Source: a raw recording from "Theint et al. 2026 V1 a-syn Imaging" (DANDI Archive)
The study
The authors inject primary visual cortex (V1) of Thy1-jRGECO1a mice with alpha-synuclein pre-formed fibrils, which seed aggregates like those in Lewy body dementias, or with a control solution. They image the awake mice through a cranial window over the following months and ask how cortical alpha-synuclein pathology affects spontaneous and visually evoked neuronal activity.

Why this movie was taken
It is one of many recordings, here of spontaneous activity in awake, head-fixed mouse 342 facing a black screen, 6 months after injection. The file does not say whether fibrils or control were injected. Two-photon imaging, upper layers of V1, depth not given. The red calcium indicator jRGECO1a brightens when neurons and their processes fire; it does not report aggregates. Left: fluorescence. Right: same field, rise above each pixel's 30th percentile in this clip, black 0% to white +76%; faint flickering grain is photon noise. Pixels 1.1 µm, each panel about 410 µm across. Clip 0 to 59.6 s, 150 frames, 0.4 s apart, each averaging 4 raw frames (10 Hz), so fast events are blurred. It is a 1-min excerpt of a 5-min recording. Frames are rigidly aligned; motion in depth and bleaching are uncorrected. No stimulus events are recorded.

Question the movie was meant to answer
Which cells or processes, if any, change in brightness without a visual stimulus, where, when and how often?

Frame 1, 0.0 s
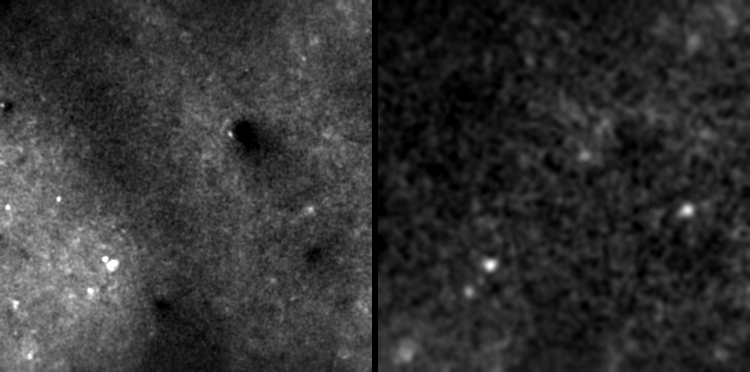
The excitatory neurons of upper-layer V1 carry jRGECO1a, which brightens when spikes open voltage-gated channels and calcium enters the cell; Thy1 lines label mainly pyramidal cells. Even in front of a black screen, the awake cortex normally stays active, driven by recurrent and long-range inputs and by arousal and movement. The study asks whether alpha-synuclein pathology alters that activity, but this mouse's treatment is unknown and the indicator cannot show aggregates.

Most of the field is hazy neuropil, the mesh of fine dendrites and axons, with few distinct cell bodies. The dark round gap is probably a blood vessel, and the broad dim bands are probably shadows of vessels above. The clip opens with sparse activity: one compact structure in the bright cluster and another across the field stand well above their own baselines, with a weaker neighbour beside the first. They could be small somata or dendrites cut in cross-section. Fainter, diffuse rises near two corners may be neuropil or out-of-focus cells. Other bright puncta show no comparable rise, so brightness alone does not mean firing. They are probably indicator stuck in lysosomes: jRGECO1a collects there as bright, poorly responsive puncta in V1 (PMC4846379) and in Thy1-jRGECO1a mice (PMC6181368). Autofluorescent lipofuscin is an alternative. Whether the raised spots are calcium transients, rather than slight shifts in depth, depends on how they decay.

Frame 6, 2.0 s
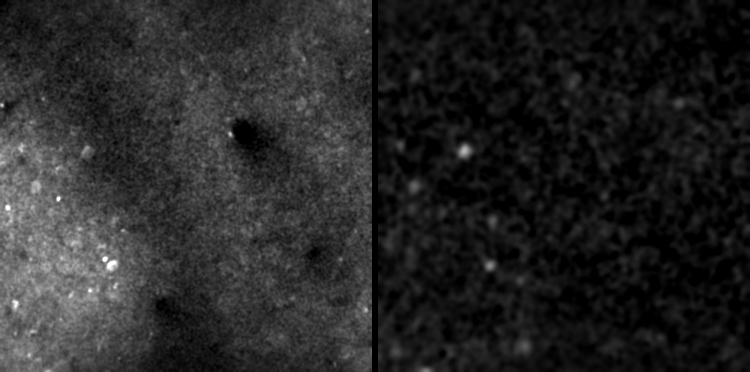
The neurons fire in turn rather than together. The structure across the field fades over about 0.8 s, a pace that fits jRGECO1a releasing calcium as the cell clears it after a short burst. The structure in the bright cluster peaks again at 0.4 s, falls to baseline by 1.2 s, rises abruptly at 1.6 s and is fading at 2.0 s, so it probably fired at least two separate bursts. Its small bright partner barely changes, which argues against a shift in depth, though it does not rule one out.

Near the vessel, two structures light up, one starting at 0.8 s, and both are bright at 1.2 s; they are nearly gone by 1.6 s. A disc about 10 µm across, small-soma sized, then rises beyond the cluster, with a weaker neighbour. The diffuse neuropil signal has ebbed, so these local events do not need a field-wide surge. Such sparse, staggered firing is typical of awake upper-layer cortex and says nothing about this mouse's treatment.

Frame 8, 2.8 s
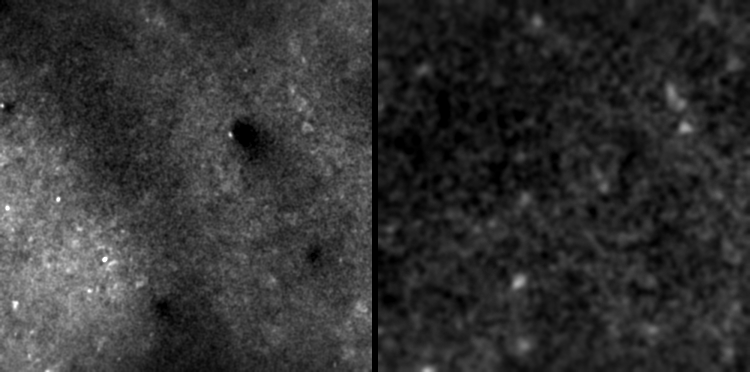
The neurons lit at 2.0 s clear their calcium while the neuropil becomes modestly more active. The soma-sized disc beyond the cluster is a faint remnant in the same place at 2.4 s and gone by 2.8 s. That speed suits jRGECO1a: in published Thy1 lines its signal halves 0.11 to 0.18 s after the last response peak (PMC6181368). The cluster's bright body fades over the same 0.8 s to a thin crescent, as a soma returning to rest would. The indicator in those lines carries a nuclear export signal (PMC6181368), so a quiet cell appears as a rim of cytoplasm around a dark nucleus; in firing it looks filled, partly because the display reaches its ceiling.

A shift in depth explains the crescent less well. Movement of a few micrometres alters small structures more than somata (PMC7318612), yet here the soma changes while the tiny puncta beside it and at the vessel's edge hold nearly steady.

A small structure near the cluster and a row of others beyond the vessel appear by 2.8 s, as a weak rise spreads through the neuropil. Shared input to many fine processes could produce both; V1 neuropil is coherent over at least 200 µm (PMC5519560). The newcomers' decay is still unseen, so they remain candidates.

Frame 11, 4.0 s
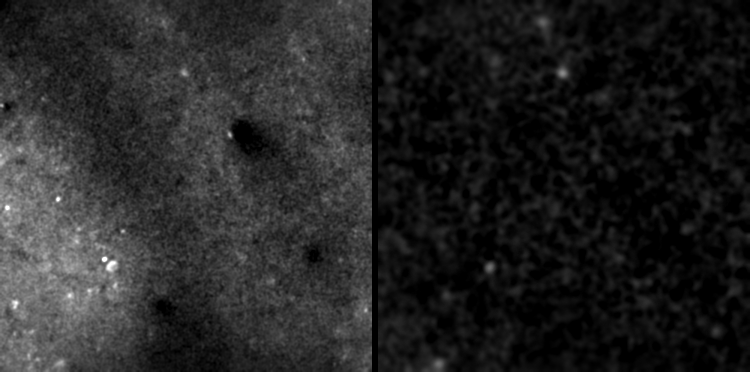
The neuropil's modest activity persists to 3.6 s and then drops across the whole field within 0.4 s, while individual neurons fire briefly and in turn. The cluster's bright body stays a dim crescent until 3.6 s, its nucleus dark, and brightens in place at 4.0 s, just as the neuropil falls. A burst in this cell therefore does not need rising neuropil activity. Its small partner keeps its size throughout, so nothing requires the plane to have moved away and back, although slight motion cannot be excluded.

The structure near the cluster weakens at 3.2 s and is gone by 3.6 s, which resembles calcium clearance. Just inside the cluster's lower side, a ring with a dark centre, probably a small soma, lights up at 3.2 s alone. Another cell in the cluster builds from 3.2 to 3.6 s, then nearly vanishes with the field-wide drop. The row beyond the vessel dims sharply within 0.4 s; that is short but compatible with jRGECO1a, so it could be firing. A compact spot on the vessel's other side outlasts the 4.0 s drop, which favours a transient of its own over a rise of the surrounding neuropil.

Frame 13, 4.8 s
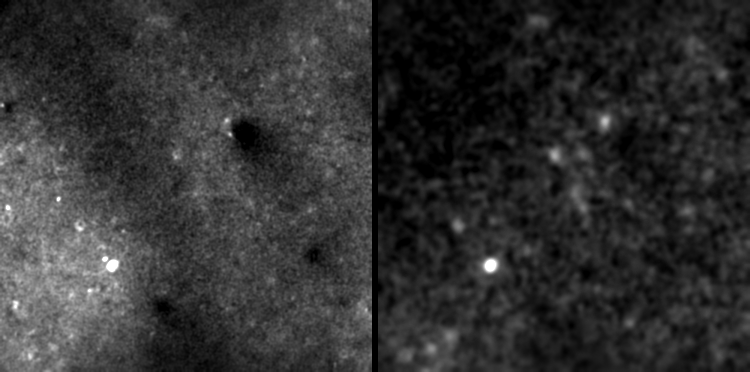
The small body in the bright cluster is a neuron firing a strong burst. Weakly raised at 4.0 s, it surges by 4.4 s while most of the field is quiet, then stays bright at 4.8 s, as expected if renewed spiking keeps calcium entering. A faint thin process leading away from it brightens at the same time, probably one of its own dendrites filling with calcium. The body holds through a weak, widespread neuropil rise at 4.8 s, whereas it faded during a similar rise at 2.8 s, so the cell does not simply follow the neuropil. Its small partner does not dim as it brightens, which also speaks against a change of plane.

The other active sites turn over quickly. The compact spot on the cluster side of the vessel is gone by 4.4 s, while another farther out peaks then and fades. By 4.8 s a spot at the vessel's edge, an elongated patch of neuropil and a ring about 10 µm across have appeared. The ring is probably a small soma with its nucleus excluding indicator. Their near-simultaneous arrival suggests shared input.

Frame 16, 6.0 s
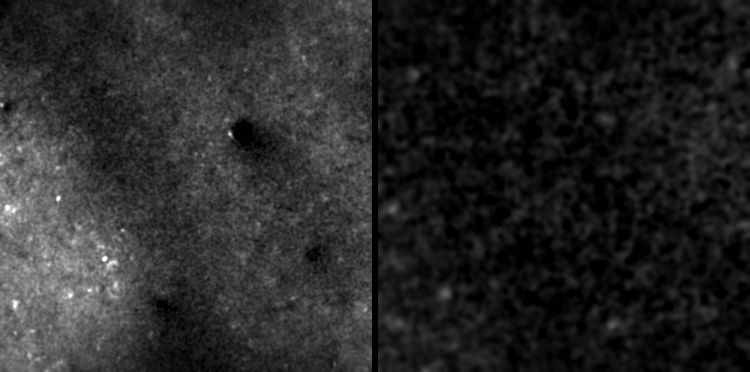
Many neurons and processes are active together at 5.2 s, then clear their calcium. The neuropil rises across the field as about a dozen scattered sites peak in that one frame, which suggests a brief shared input. By 5.6 s nearly all have dropped, and at 6.0 s almost nothing exceeds its baseline. Falls within 0.4 s are within reach of jRGECO1a, whose signal halves in 0.1 to 0.4 s after responses in mouse V1 (PMC6181368, PMC4846379).

The cluster's bright body declines in steps over the same period, from a filled disc to a crescent around its nucleus, reaching its resting rim by 6.0 s. The spot at the vessel's edge also peaks at 5.2 s and fades in place, while the bright punctum beside it stays unchanged, so a shift in depth is not needed there.

Two small sites decline more slowly. One lies within the former elongated patch near the vessel; the other is farther across the field. Both are still raised at 5.6 s and gone at their own positions by 6.0 s, consistent with slightly longer calcium transients.

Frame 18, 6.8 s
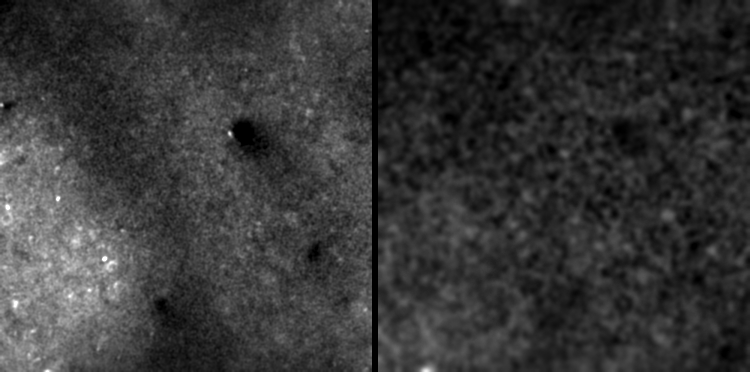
The neuropil is becoming active again, first weakly across much of the field at 6.4 s, then more strongly by 6.8 s around the bright cluster. A graded, regional rise would fit shared input depolarising many fine dendrites and axons, perhaps with out-of-focus cells adding to it. The cluster's body keeps its resting outline, so this rise does not need that neuron to fire. The vessel lumen stays dark as its surroundings brighten, which argues against a simple added glow. The small bright punctum at the vessel's edge holds its brightness, so a change of depth is not needed either, although slight motion cannot be excluded.

Individual sites remain brief. A few spots and a diffuse patch beyond the vessel rise at 6.4 s and mostly fade by 6.8 s. A bright structure then appears abruptly at the field's edge beyond the cluster, where it had also flashed earlier; there, firing cannot be separated from tissue moving into view.

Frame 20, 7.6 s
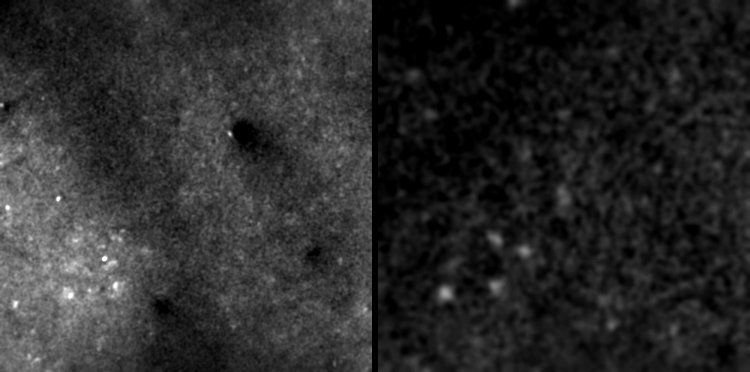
The neuropil's activity is ebbing while a few neurons or dendrites around the bright cluster become active, so local signals again do not track the field-wide level. The diffuse rise falls in steps from 6.8 to 7.6 s, compatible with calcium clearing from many fine processes.

The best firing candidate lies just outside the cluster: it appears at 7.2 s and is dimmer, in the same place, at 7.6 s, as expected if calcium enters quickly and is cleared more slowly. A second spot, toward the vessel, appears with it but becomes a faint, elongated remnant. Two structures inside the cluster rise most at 7.6 s, so any firing would be staggered.

The edge structure from 6.8 s fades as a ring-like profile lights up farther inside at 7.2 s alone. The ring is probably a separate soma, its nucleus free of indicator, that fires one short burst; a transient of this length is plausible for jRGECO1a, though with a single frame firing cannot be proved. The cluster's bright body, faintly raised at 7.2 s, is back to its resting rim by 7.6 s.

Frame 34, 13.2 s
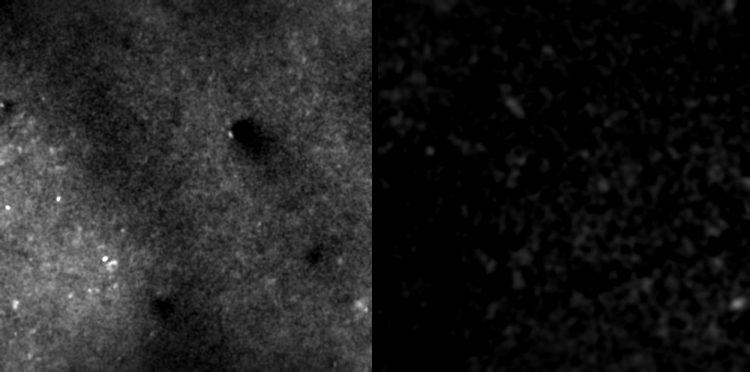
The neurons keep firing sparsely and in turn, and the neuropil then falls into its quietest state so far. A structure in the cluster that rose at 7.6 s peaks at 8.0 s and is dimmer in the same place at 8.4 s. A compact spot beside the smaller dark gap is bright at 9.6 s, still raised at 10.4 s, brightens slightly again at 10.8 s and is gone by 11.2 s; renewed spiking probably prolonged it. At 10.8 s a site just above the cluster's bright body flares and fades in place within about 0.8 s.

The cluster's bright body then makes the strongest rise of this interval. From its resting rim it climbs to a filled disc by 11.6 s, holds at 12.0 s and declines in place through 12.4 and 12.8 s to a crescent at 13.2 s, halving in about 1.4 s. A fast climb and slower fall through the same shapes is what a burst, probably prolonged by further spikes, would produce. A far-corner site hundreds of micrometres away rises with it.

By 13.2 s the neuropil around the cluster sits at or below its baseline, while the far side still shows faint signal. Shared input has probably dropped there.

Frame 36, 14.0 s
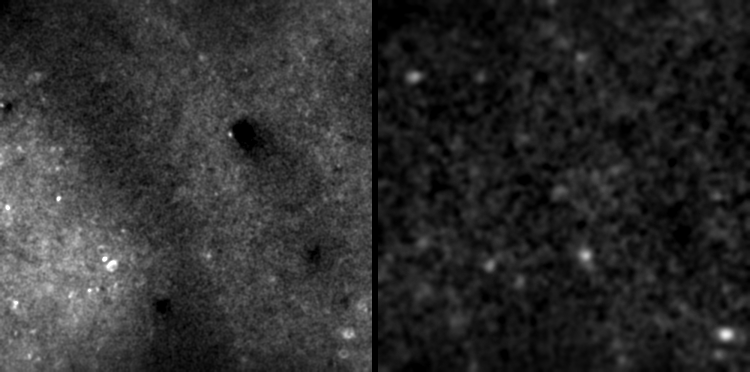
The neuropil comes back first, then several neurons fire. At 13.6 s its signal recovers weakly across the field, including around the bright cluster, and by 14.0 s it has risen further. That fits renewed shared input to many fine processes, although slight motion could add to it.

One firing candidate lies just outside the cluster: barely raised at 13.2 s, it peaks at 13.6 s and dims in place by 14.0 s, as calcium clearance would produce. A spot across the field appears at 13.6 s and has faded by 14.0 s.

At 14.0 s the cluster's body climbs again from its resting rim, filling in as calcium enters, while the puncta near it and at the vessel's edge stay as they were. Two ring-like profiles, probably small somata with indicator-free nuclei, appear together near the far edge. They were dark at their own positions 0.4 s before, so a brief shared burst in neighbouring cells is likely, with their decay still to be seen. New spots elsewhere may be firing too.

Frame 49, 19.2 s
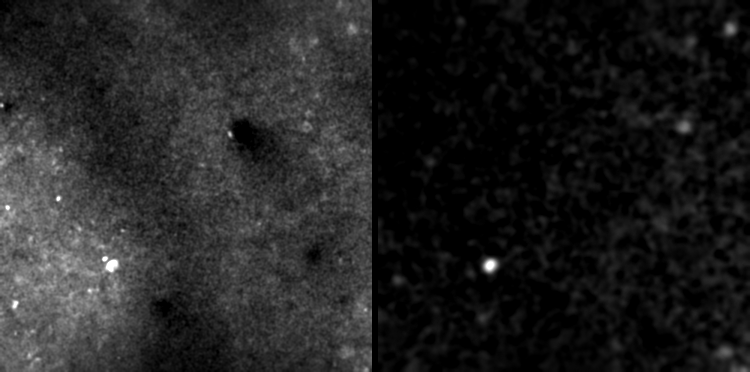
The neuron in the cluster fires repeatedly, in at least three bursts. It is filled and bright at 14.4 to 15.2 s, 17.2 to 17.6 s and again at 19.2 s; between them it fades through a ring to a dim rim, lowest at 16.8 s. Each climb takes one or two frames and each fall takes longer, as calcium influx and clearance would produce. The shape repeats because the same cytoplasm surrounds the same dark nucleus. A spot near the far corner, hundreds of micrometres away, is also bright at 17.2 to 17.6 and 19.2 s and quiet at 18.4 s, as it was bright at 11.6 s, so the two probably share input.

Other neurons fire on their own schedule. A site near the vessel that was active at 1.2 s brightens again at 15.2 s. At 16.8 s, when the cluster neuron is near its lowest, a soma at the cluster's upper side flares; a faint rim marks the same place at 16.4 and 17.2 s, so the cell was there all along and fired one brief burst.

The neuropil rises weakly around the cluster at 14.8 and 16.8 s, then quietens there by 19.2 s while the far side keeps a faint signal. The bright neuron therefore does not simply follow local neuropil activity.

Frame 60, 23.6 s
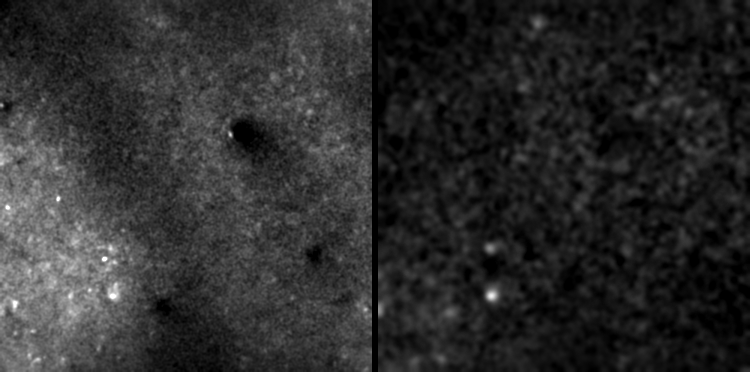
The cluster neuron ends a sustained bout of firing, and others take over in turn. It is bright from 19.2 to 20.8 s with a second push at 20.0 s, then dims in place to a faint rim by 21.6 s, which calcium clearance explains. At 20.4 s the neuropil falls almost silent across the field while this neuron is still bright, so its burst is its own. At 19.6 s a site above the cluster flares together with two across the field.

A small site below the cluster builds unevenly from 19.2 s to its brightest at 22.0 s, then fades in place to a weak trace at 22.8 s. Repeated spiking could produce that.

Just below the bright neuron, one small soma peaks at 22.8 s, showing a ring as it dims at 23.2 s, and another about 10 µm away peaks at 23.6 s. They are probably two neighbours firing in turn, because both outlines are visible at 23.2 s. The edge structure bright at 22.8 and 23.2 s has weakened by 23.6 s; it lies where motion could bring tissue in, so it remains ambiguous. The neuropil rises weakly across the field at 22.0 s and stays somewhat raised, consistent with renewed shared input.

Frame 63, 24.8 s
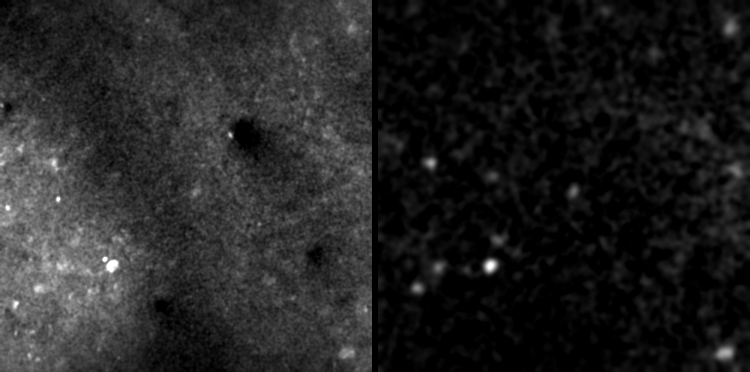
Several neurons or dendrites fire close together as the neuropil quietens. By 24.0 s the weak neuropil rise has fallen, while the cluster neuron climbs from its resting rim; it is filled and bright by 24.4 s and brighter still at 24.8 s, as continued spiking would produce. Calcium rising in a cell while the surrounding haze falls is hard to explain by one shared cause.

Two compact sites around the cluster give good evidence for calcium transients. One, toward the near edge, is absent at 24.0 s, surges by 24.4 s and is much dimmer in place at 24.8 s; the other, above the cluster, starts at 24.0 s and follows the same peak and fall. This fits fast calcium entry and slower clearance. Two sites near the far corners also rise from 24.0 s. One of them brightened with the cluster neuron at 11.6, 17.2 and 19.2 s, so brief shared input is likely. The small soma just below the bright neuron is still raised at 24.0 s and has faded in place by 24.4 s, completing its own transient.

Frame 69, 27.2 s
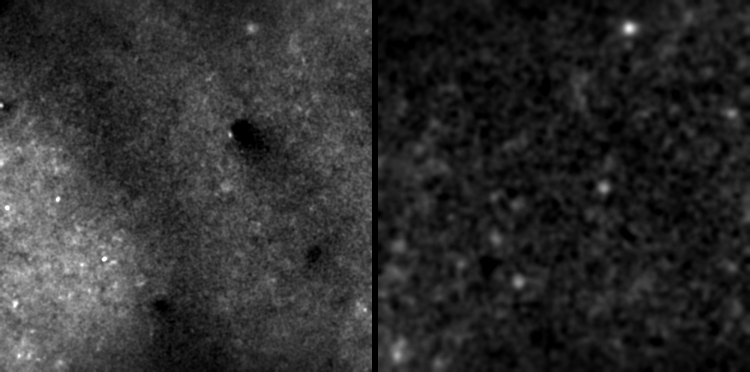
Several neurons complete long or brief transients while the neuropil rises later and separately. The cluster neuron reaches its peak at 25.2 s, then dims steadily through a ring to its faint rim by 27.2 s, a decline of about 2 s that calcium clearance with some further spiking would give. A far-corner site follows much the same course, bright at 25.2 to 25.6 s and almost gone by 27.2 s, so the two probably share input. A site near the smaller dark gap appears at 25.2 s, dims in place by 25.6 s and is almost gone by 26.0 s, as a brief burst would look; it was also active at 0.0 and 12.4 s. The site above the cluster also fades in place, nearly gone by 25.6 s.

The neuropil signal rises across the field from 26.4 s, just as these cells quieten, so local bursts and the diffuse signal are again out of step.

A site just above the bright neuron peaks at 26.4 s and fades in place, against the rising neuropil, favouring firing. A soma-sized spot beyond the vessel, faint at 26.8 s, is bright at 27.2 s; its decay is not yet seen.

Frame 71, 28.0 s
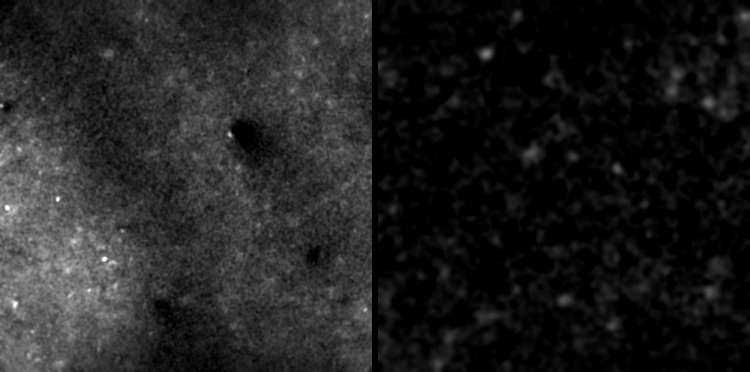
Several neurons or dendrites fire together at 27.6 s, and the neuropil then quietens abruptly. Three compact sites hundreds of micrometres apart, one far above the cluster, one near its lower side and one below the smaller dark gap, are absent or weak at 27.2 s. They rise together by 27.6 s and are dimmer in place at 28.0 s, which fits fast calcium entry and slower clearance; brief shared input could synchronise them.

The neuropil falls by about 6% across the field within the same 0.4 s. The cluster neuron stays at its resting rim before, during and after that fall, and the puncta beside it stay put, so a change of plane is not needed. A withdrawal of shared input, with calcium clearing quickly from fine processes, is the simpler reading.

The soma-sized spot beyond the vessel is nearly gone by 27.6 s. That is brief, but jRGECO1a in Thy1 lines can halve in under 0.2 s (PMC6181368), so a short burst remains plausible. A diffuse patch beyond the vessel stays raised at 28.0 s, perhaps local neuropil activity.

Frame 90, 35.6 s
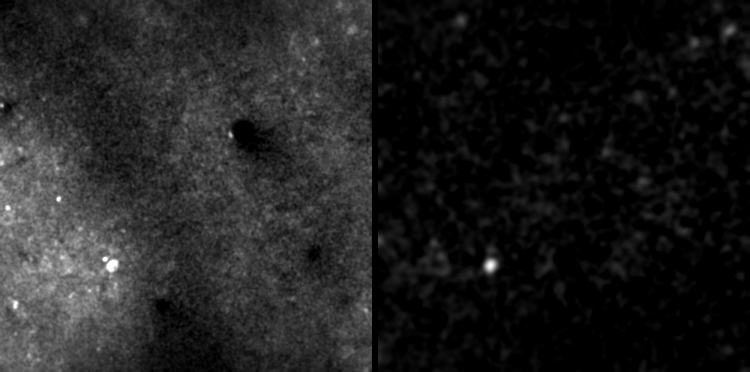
The cluster neuron moves from rest into repeated firing while the neuropil passes through near silence. It makes a modest rise at 30.0 to 30.8 s, rests as a faint rim from 31.6 to 33.2 s, then leaps to a filled, bright body within 0.4 s at 33.6 s. It dims in place through a ring at 34.4 s to a rim by 35.2 s, and surges again at 35.6 s. A rise in one frame and a fall over about 1.6 s, through the same shapes each time, is a clear calcium transient, and the two surges are separate bursts.

Beyond the vessel, a ring about 10 µm across appears at 34.0 s, holds at 34.4 s and is fainter in the same place at 34.8 s. It is probably a small soma, nucleus dark, that fired once; such a fade without change of outline favours calcium over passage through focus.

The neuropil rises first on the cluster side, around 30 to 31 s, as a site above the cluster flares at 31.2 s. It falls to near silence from 32.0 to 33.2 s, then rises mainly across the opposite, lower side at 34.4 s. That regional pattern would fit shifting local input.

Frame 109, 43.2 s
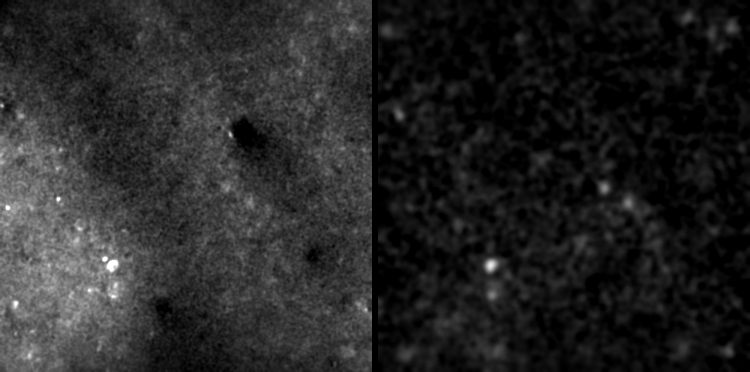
A neuron beside the dark gap at the cluster-side edge fires one of this interval's strongest bursts. Quiet at 40.0 s and barely raised at 40.4 s, it leaps to its peak at 40.8 to 41.2 s, declines to less than a third by 42.0 s, brightens again at 42.8 s and is fading at 43.2 s. The second rise shows that renewed spiking prolonged the signal. The neuropil and the cluster neuron rise and fall independently meanwhile, so a shared depth shift explains it poorly.

At 39.2 s, a soma with a thin tail tens of micrometres long lights up above the cluster; it is the soma-sized disc that was active at 2.0 s, now with a process, probably a dendrite, filling with calcium. Its rounded part rises again at 42.0 s after a gap.

The cluster neuron stays raised from 35.6 to 38.8 s, its longest active bout here, rests with a small rise at 40.4 s, and fires again at 43.2 s. A site near the vessel brightens at 36.4 and 37.6 s and again around 42.8 to 43.2 s, so shared input is possible. The neuropil rises broadly in one frame at 39.2 s, but mainly on the cluster side at 42.0 s.

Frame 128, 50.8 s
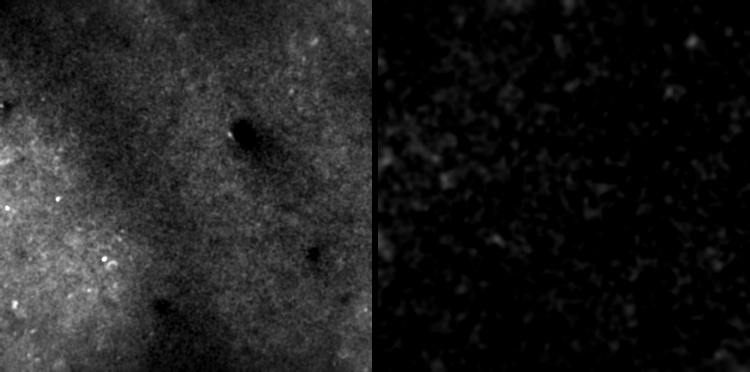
The cluster neuron fires a strong burst just before the neuropil collapses into its quietest state in this clip. The neuron leaps from its resting rim at 45.6 s to a filled body at 46.0 s, holds to 46.8 s, then fades through a ring to a rim by 48.4 s, halving in about 0.6 s. That is calcium entering fast and clearing more slowly.

The neuropil fluctuates until 46.8 s, then drops by about 7% across the whole field within 0.4 s and stays near silent to 48.4 s. The bright puncta, which carry little calcium signal, keep their contrast through the drop, so neither dimmer illumination nor a change of depth explains it well. Many fine processes probably lost shared input together. The signal returns weakly from 48.8 s, which bleaching would not allow, has a brief broad rise at 50.4 s, and by 50.8 s is weak, mostly on the cluster side.

In the cluster's outer part, away from the vessel, another neuron or dendrite flickers at 44.4 s, rises more at 45.2 to 45.6 s as the neuropil falls, and is gone by 47.2 s; a few short bursts would fit. A row of three small sites above the cluster at 44.4 s has faded by 45.6 s, so brief firing is possible.

